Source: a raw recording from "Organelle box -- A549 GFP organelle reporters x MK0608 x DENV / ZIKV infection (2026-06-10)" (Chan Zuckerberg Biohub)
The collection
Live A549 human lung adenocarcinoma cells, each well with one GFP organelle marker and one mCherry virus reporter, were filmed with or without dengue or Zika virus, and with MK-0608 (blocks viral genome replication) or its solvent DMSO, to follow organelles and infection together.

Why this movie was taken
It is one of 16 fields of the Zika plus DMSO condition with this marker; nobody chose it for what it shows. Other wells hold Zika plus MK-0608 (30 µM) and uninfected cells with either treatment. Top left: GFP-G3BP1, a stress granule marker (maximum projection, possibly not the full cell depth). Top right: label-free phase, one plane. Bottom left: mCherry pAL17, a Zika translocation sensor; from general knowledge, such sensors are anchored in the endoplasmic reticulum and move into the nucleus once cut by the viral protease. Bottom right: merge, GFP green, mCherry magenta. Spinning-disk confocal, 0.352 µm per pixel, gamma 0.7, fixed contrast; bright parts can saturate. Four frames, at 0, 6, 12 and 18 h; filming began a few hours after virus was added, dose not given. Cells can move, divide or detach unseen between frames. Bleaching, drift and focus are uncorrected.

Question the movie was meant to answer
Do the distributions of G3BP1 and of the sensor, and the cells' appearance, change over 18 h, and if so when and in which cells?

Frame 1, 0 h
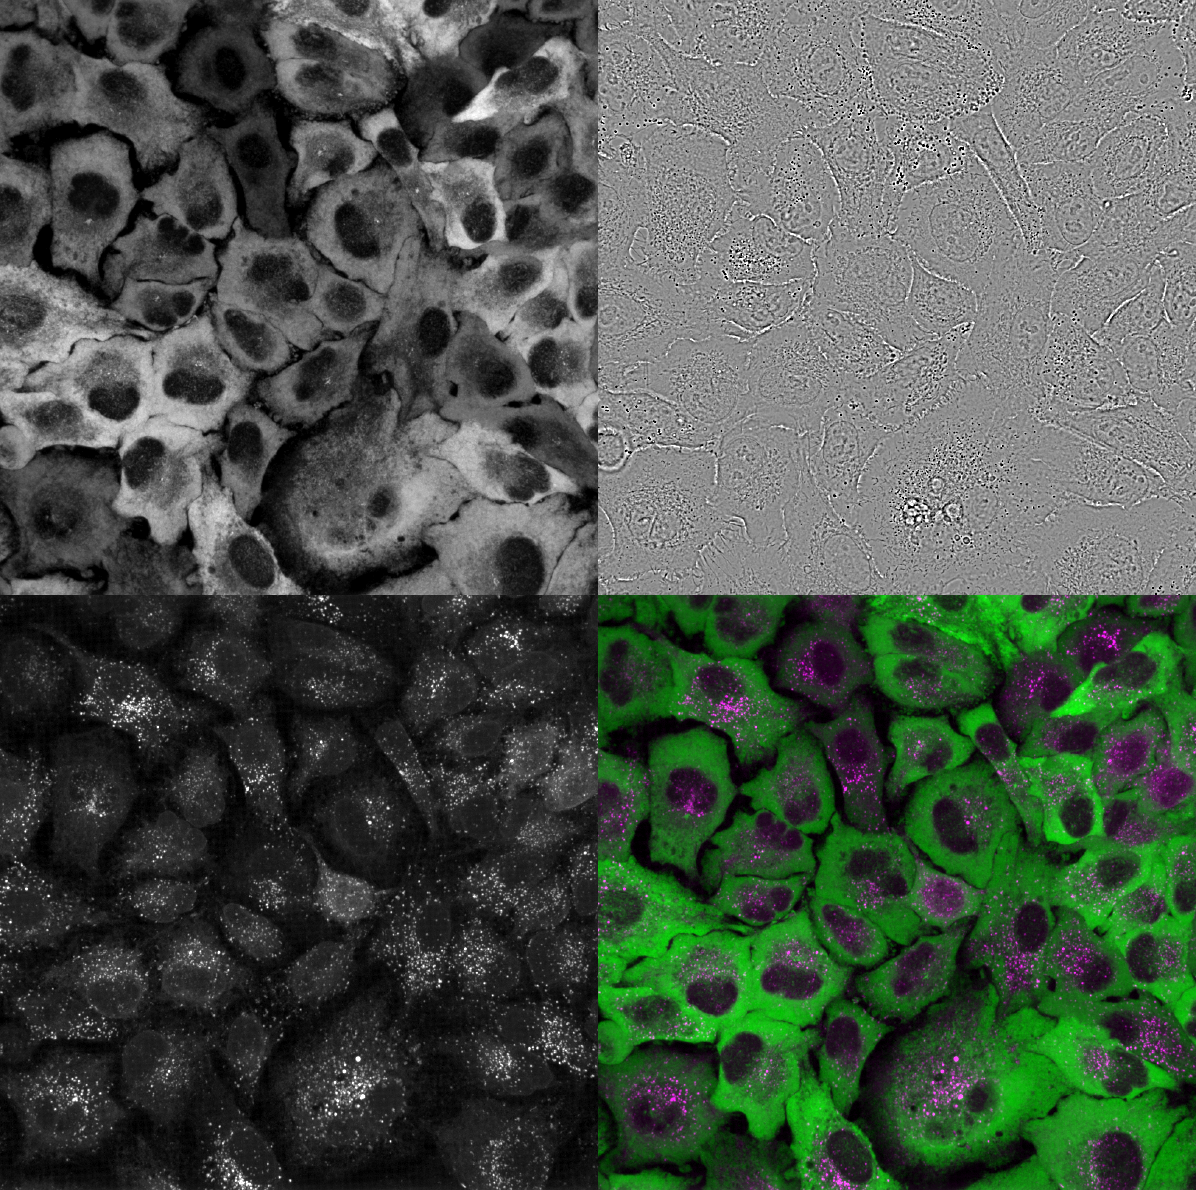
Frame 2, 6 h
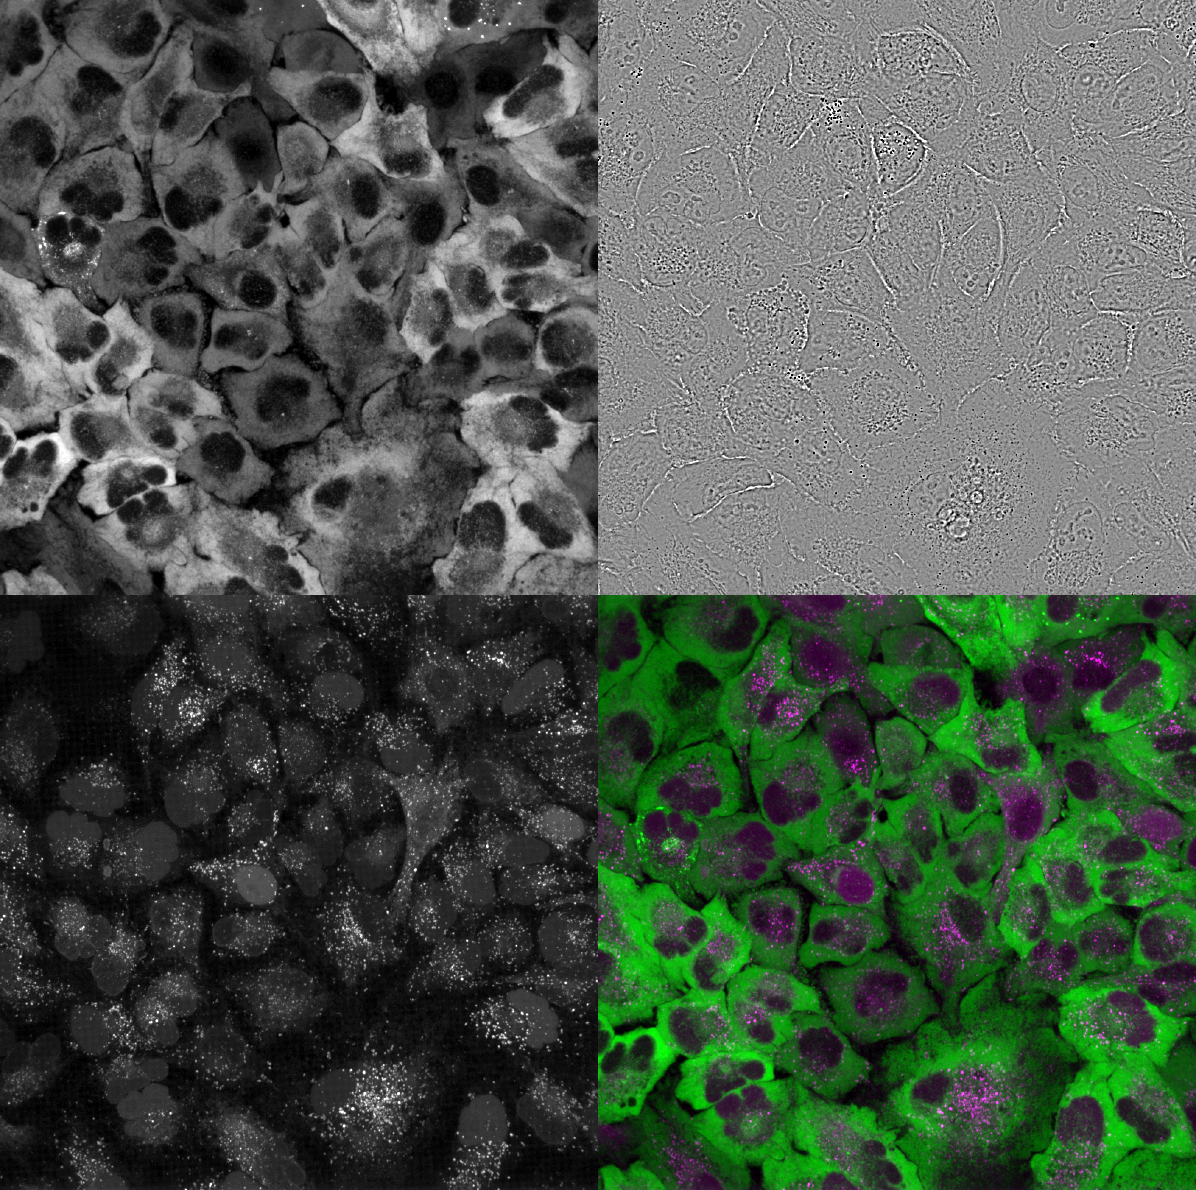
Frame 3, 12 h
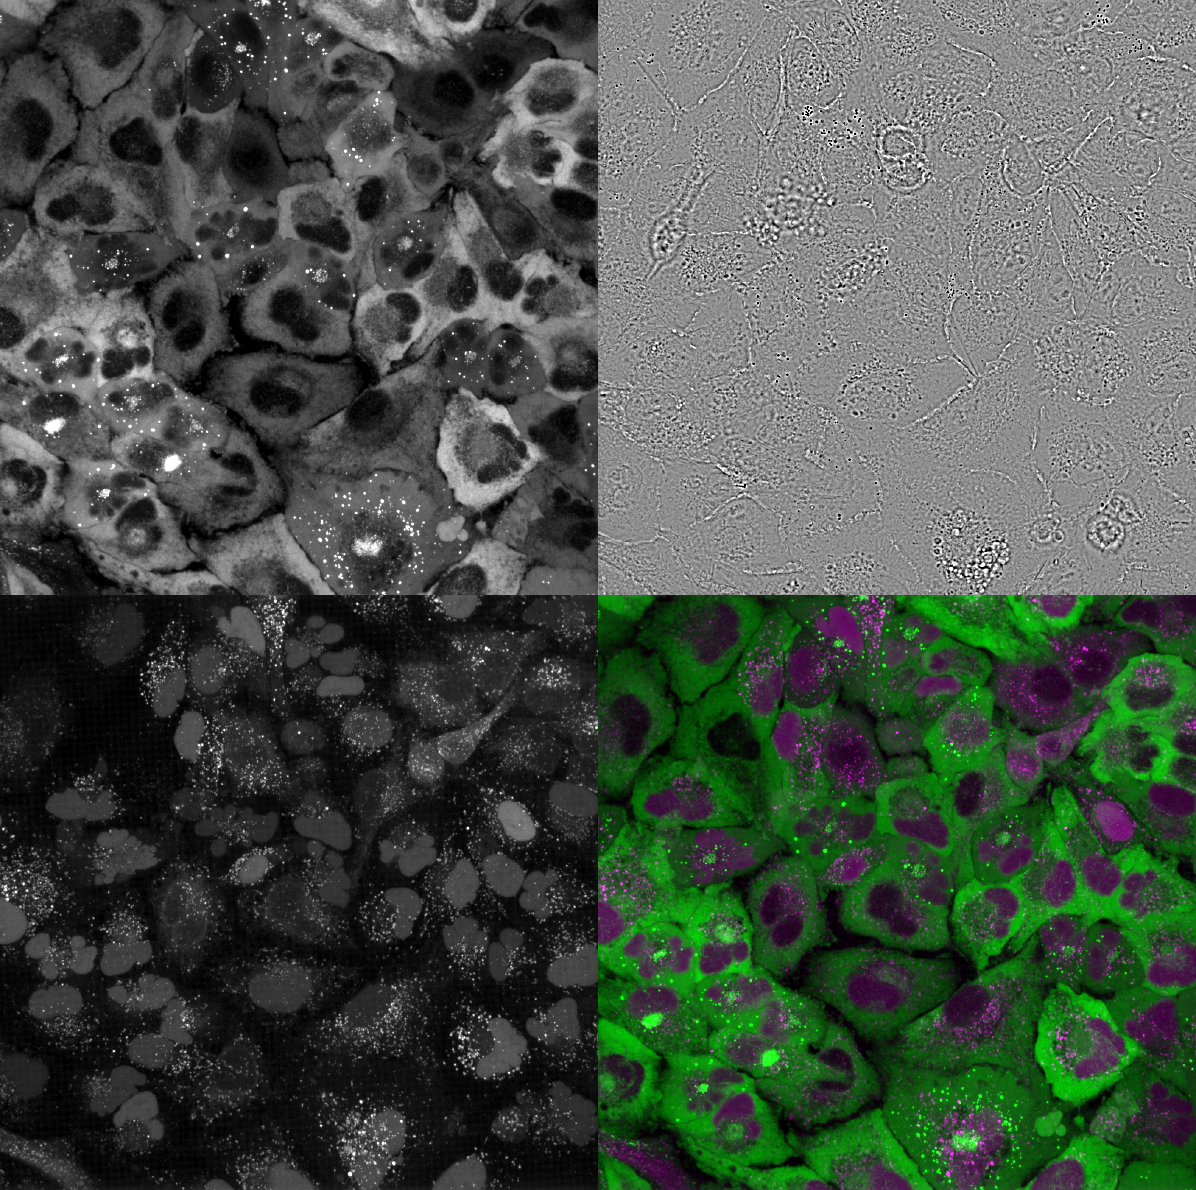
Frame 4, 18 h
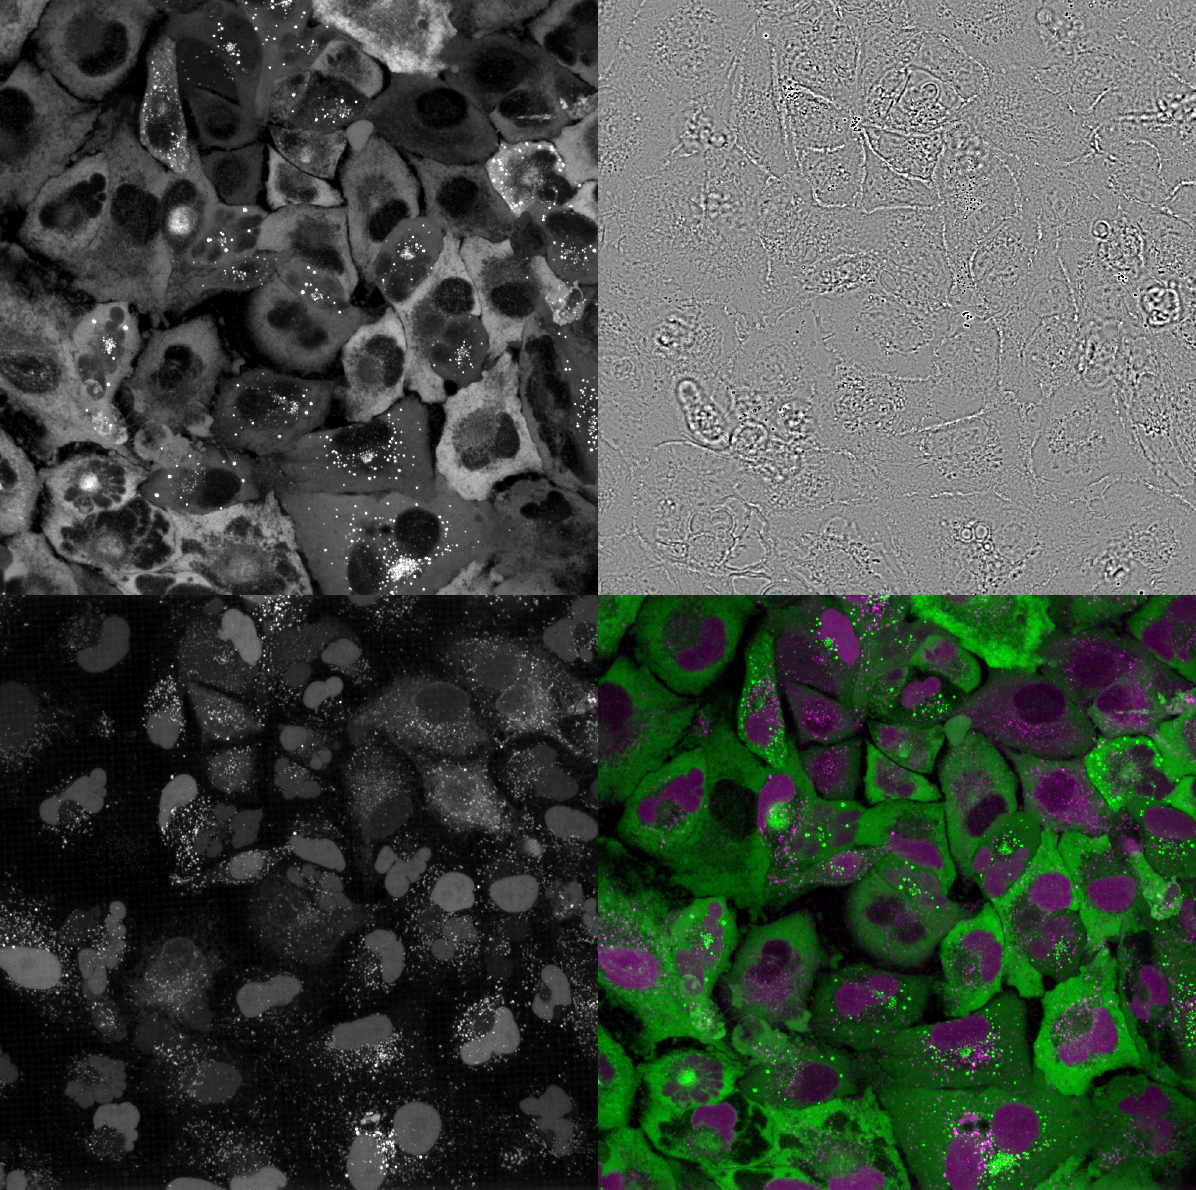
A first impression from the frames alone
Some cells enrich G3BP1 in one broad juxtanuclear body or halo, with few or no scattered granules. The notes treat the central cluster as an accompaniment to scattered foci. Some cells instead show a rounded G3BP1 body with a bright core and graded halo, capped by the nucleus, while the rest of the cytoplasm looks nearly free of foci. Separate recruitment at one organelle zone, before or without true stress granule assembly, would explain this and might account for conflicting reports on whether G3BP1 joins Zika replication sites. That is inference. A thick cytoplasmic mound in the maximum projection could produce a milder version, but probably not the bright core.

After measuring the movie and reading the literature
A smooth G3BP1 ball beside Zika-infected nuclei
In a minority of Zika-infected lung cells, a protein that marks stress granules gathers in one smooth ball a few micrometres wide beside the nucleus, with few granules of its own visible by eye: 21 of 22 image tiles scored with such a ball at 18 h came from infected, untreated fields, all of them from a single well.

What cannot be tested comes first. The claim that G3BP1 joins a viral replication or organelle zone, separately from true stress granules, needs viral, centrosome and granule markers, unprojected stacks and cycloheximide. None exists here. A per-cell co-occurrence test was not run, and all infected DMSO fields are one well.

What is seen: Zika-infected A549 cells show G3BP1 in different arrangements. Many have discrete granules plus a granular juxtanuclear cluster. A minority have one smooth ball beside the nucleus with few granules of their own by eye. Both 18 h examples of the first reader are strong. The 6 h example is not enriched: its core equals its outer cytoplasm.

In shuffled, unlabelled tiles at 18 h, a smooth bright body was scored in 21 of 201 infected tiles and 1 of 56 uninfected or drug tiles (p=0.055). The 21 are about 16 distinct bodies, which weakens the test. Earlier, 8 of 207 infected and 0 of 79 control tiles were positive, none at 0 h. Several results went the other way. Faint halos occurred in 8 of 201 infected and 6 of 56 control tiles, so only strong bodies can be tied to infection. The automatic counts did not separate conditions, and automatic peripheral spots were 5 or fewer in only 3 of 21 positive tiles, though neighbours contribute.

Bodies are about 6 um wide. Their core is 1.45 times (median; range 1.10-3.17) the brightest tenth of the nearby ring; the larger 3.2-fold figure uses a ring that includes dark nuclei. The maximum projection could have produced the faint halos, and could blur a granule cluster into a ball. It is a less likely source of the strong bodies: sensor background is no higher in the core than 4 um out, although it is higher than at 11 um.

Three cells linked by eye kept a central body over 6-12 h without clear granules, but brightness was not steady. This does not show that bodies precede granules; one possible conversion was seen.

The likeliest explanation, inferred, is the core of the Zika viroplasm, which gathers around the centrosome and indents the nucleus. Granule clusters and aggresome-like inclusions remain possible. The nearest opened paper reports G3BP1 with Zika dsRNA and replication complexes in fixed Huh7 cells; another saw no enrichment in RNase L-knockout A549 cells. What remains new is the smooth, live, single-cell form and its timing, unless the paper I could not open describes it. No paper accompanies the data.

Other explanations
1) Dense cluster of ordinary stress granules or RNase L bodies, blurred by projection and downsizing (about 22%). For: granular central clusters are common and 10 tiles at 18 h had a bright body plus granules. Against: bodies look smooth while granules are resolved in neighbouring cells of the same image. 2) Aggresome-like inclusion or late-infection/dying-cell condensate at the centrosome (about 15%). For: single juxtanuclear site, late brightening, tagged protein, textured cytoplasm in some cells. Against: some cells are flat and look healthy; not decisive. 3) Thickness, or cytosol showing through a hole in a dense organelle zone, in the maximum projection (about 8% for strong bodies; likely for faint halos, which also occur in 6 of 56 control tiles and need no enrichment). For: sensor background in the core (0.035) is above that at 11 um (0.014). Against: it is not above that at 4 um (0.041) while GFP there is much lower; uninfected juxtanuclear zones look dim by eye. The sensor is not a volume marker and no GFP-only control exists. 4) Saturation or gamma: rejected for most bodies (2 of 22 tiles saturated). 5) mCherry bleed-through: unlikely, puncta surround rather than match the body. The remaining few percent is unassigned.

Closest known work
Nearest: PMC6613768 (passages opened): fixed Zika-infected Huh7; G3BP1 strongly colocalizes with dsRNA, partly with NS5, colocalizes with envelope, co-fractionates with replication complexes; about 10% of cells had granules. Same: G3BP1 relocates to viral sites. Left as new: a smooth body seen live in single cells, its 6-12 h onset and its absence in one inhibitor-treated field; figures not viewed. PMC10830107 (opened): RNase L-knockout A549; G3BP1 not enriched in Zika replication organelles, 10% of cells with canonical granules; conflicts with the replication-site reading. PMC8699624 (opened): toroidal viroplasm, centrosome core, bean-shaped nucleus; no G3BP1 in passages read. PMC13517270 (opened): centrosome-cored compartment, NS3-driven; no G3BP1 in passages returned. PMC10754076 (opened for search terms, no match; abstract): perinuclear main replication compartments, live. PMC11962251 (review, passages opened): says flaviviruses recruit G3BP1 to replication sites. PMC12282152 (not opened, abstract): an arterivirus recruits G3BP1 to replication sites without granules. PMC5533921 (Hou 2017, A549) could not be opened, so an earlier description there is not excluded.

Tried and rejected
A first bump detector gave about 100 hits per infected frame listed, mostly edges. A template detector's automatic 'strong and few peripheral spots' count went against the reading: 12 in the uninfected and 5 in the drug field at 18 h, 2-4 in infected fields; it accepts bright edges and counts neighbours' granules, hence tile scoring. Scoring was by one observer, with granules visible in tiles, so infected tiles could be recognised. Faint halos were as common or commoner in controls (6 of 56 vs 8 of 201). Nuclear sensor did not separate smooth-body from granular cells (p=0.13). Not run: a per-cell co-occurrence test (needs cell segmentation) and other drug or uninfected fields (the five movie openings were used). One C6_1 cell seems to go from a smooth body at 12 h to body plus granules at 18 h, by eye only.

